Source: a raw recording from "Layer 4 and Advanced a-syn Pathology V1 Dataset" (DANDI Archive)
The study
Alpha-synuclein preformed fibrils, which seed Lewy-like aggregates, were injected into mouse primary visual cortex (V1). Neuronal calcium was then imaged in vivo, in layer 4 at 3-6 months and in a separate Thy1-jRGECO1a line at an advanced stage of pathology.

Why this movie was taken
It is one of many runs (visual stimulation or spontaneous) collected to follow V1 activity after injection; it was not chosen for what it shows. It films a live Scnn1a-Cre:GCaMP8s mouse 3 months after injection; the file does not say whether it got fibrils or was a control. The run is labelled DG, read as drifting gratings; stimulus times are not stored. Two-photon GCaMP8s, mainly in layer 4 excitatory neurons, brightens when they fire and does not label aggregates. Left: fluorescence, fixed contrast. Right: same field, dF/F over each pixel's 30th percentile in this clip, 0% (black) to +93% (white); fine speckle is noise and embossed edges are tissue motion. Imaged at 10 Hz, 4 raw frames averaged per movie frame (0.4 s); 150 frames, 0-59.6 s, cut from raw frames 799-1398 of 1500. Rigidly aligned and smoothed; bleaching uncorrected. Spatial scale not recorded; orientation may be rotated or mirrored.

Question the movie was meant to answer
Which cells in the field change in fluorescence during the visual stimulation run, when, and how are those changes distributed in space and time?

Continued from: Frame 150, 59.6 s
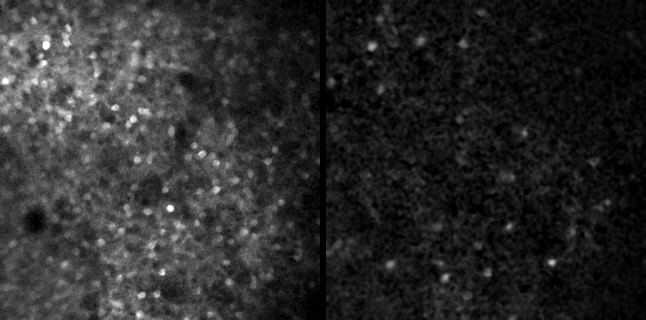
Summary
Layer 4 excitatory neurons in mouse V1 receive thalamic and recurrent input. Their spikes admit calcium, which brightens GCaMP8s until it is cleared. Here, small, changing sets of neurons became active while most stayed near baseline. Corner neurons and scattered cells alternated from 0 to about 15.6 s. The corner group then fell nearly silent for about 20 s although its cells kept their resting shapes, while neurons elsewhere fired: a mid-field cell from about 17 s, and two edge neighbours with a distant flank cell at 28.0-28.8 s. Activity nearly ceased by 33.6 s and recovered from 36.4 s. The corner ensemble was most active from 40 to 54.4 s, with brief activity elsewhere near 50 and 53.6 s, and had partly declined by 59.6 s. Signals often lasted seconds, although GCaMP8s halves in about 0.2 s in mouse brain [PMC10060165], so repeated spiking is likely. Field-wide neuropil rose and fell by 10-30%. Resting cell bodies mostly kept a constant excess over it, so added dendritic and axonal signal explains these swings better than illumination or defocus; clear blur was limited to moments near 16.0, 18.0, 27.2, 35.6 and 37.6 s.

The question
The movie answers this partly. A minority of neurons change at staggered times, spread across the field but most densely in the corner, which is active in two periods (before about 16 s and after 36 s). The frames at 14.4, 30.4, 40.8 and 59.6 s show different active sets; 40.8 s is especially convincing because strong somata stand above a nearly dark background. Uneven labelling or optical access could exaggerate the corner bias. Single-cell onsets at the blurred moments are uncertain. The neuropil has a time structure: it tends to rise every 4.0 s. Stimulus times are missing, and onsets of individual cells showed no clear preference within that cycle, so tuned and spontaneous spikes cannot be separated cell by cell. Without treatment identity or a comparison group, the movie says nothing about synuclein effects.

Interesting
1. The neuropil cycles at 4.0 s, which explains about a quarter of its faster fluctuation. The same period is the best fit in four other grating-labelled runs, including one from this mouse, and is absent from this mouse's spontaneous run. A repeating stimulus probably drives it, fitting reports that gratings evoke reliable, spatially coherent neuropil responses in V1 layer 2/3 [PMC5519560]. The change is proportional to labelling, unlike stray screen light. Confidence is moderate to high; stimulus timestamps would settle it.

2. The corner group was nearly silent from about 16 to 36 s, and the silence began and ended near tissue movements. A change in arousal, local inhibition or input is possible. Confidence is high that the cells stayed in view, because the corner's resting pattern was preserved, but low about the cause; pupil, locomotion and stimulus records could separate these.

3. Three touching corner neurons fired partly independently from 40 to 50 s: two of them were only weakly correlated (about 0.3), one dipping at 44-45.6 s and the other fading after 48 s. This could reflect shared input with different tuning. Confidence is moderate, because optical spill could inflate the overlap; repeated gratings, neuropil-corrected traces and paired recordings would test it.

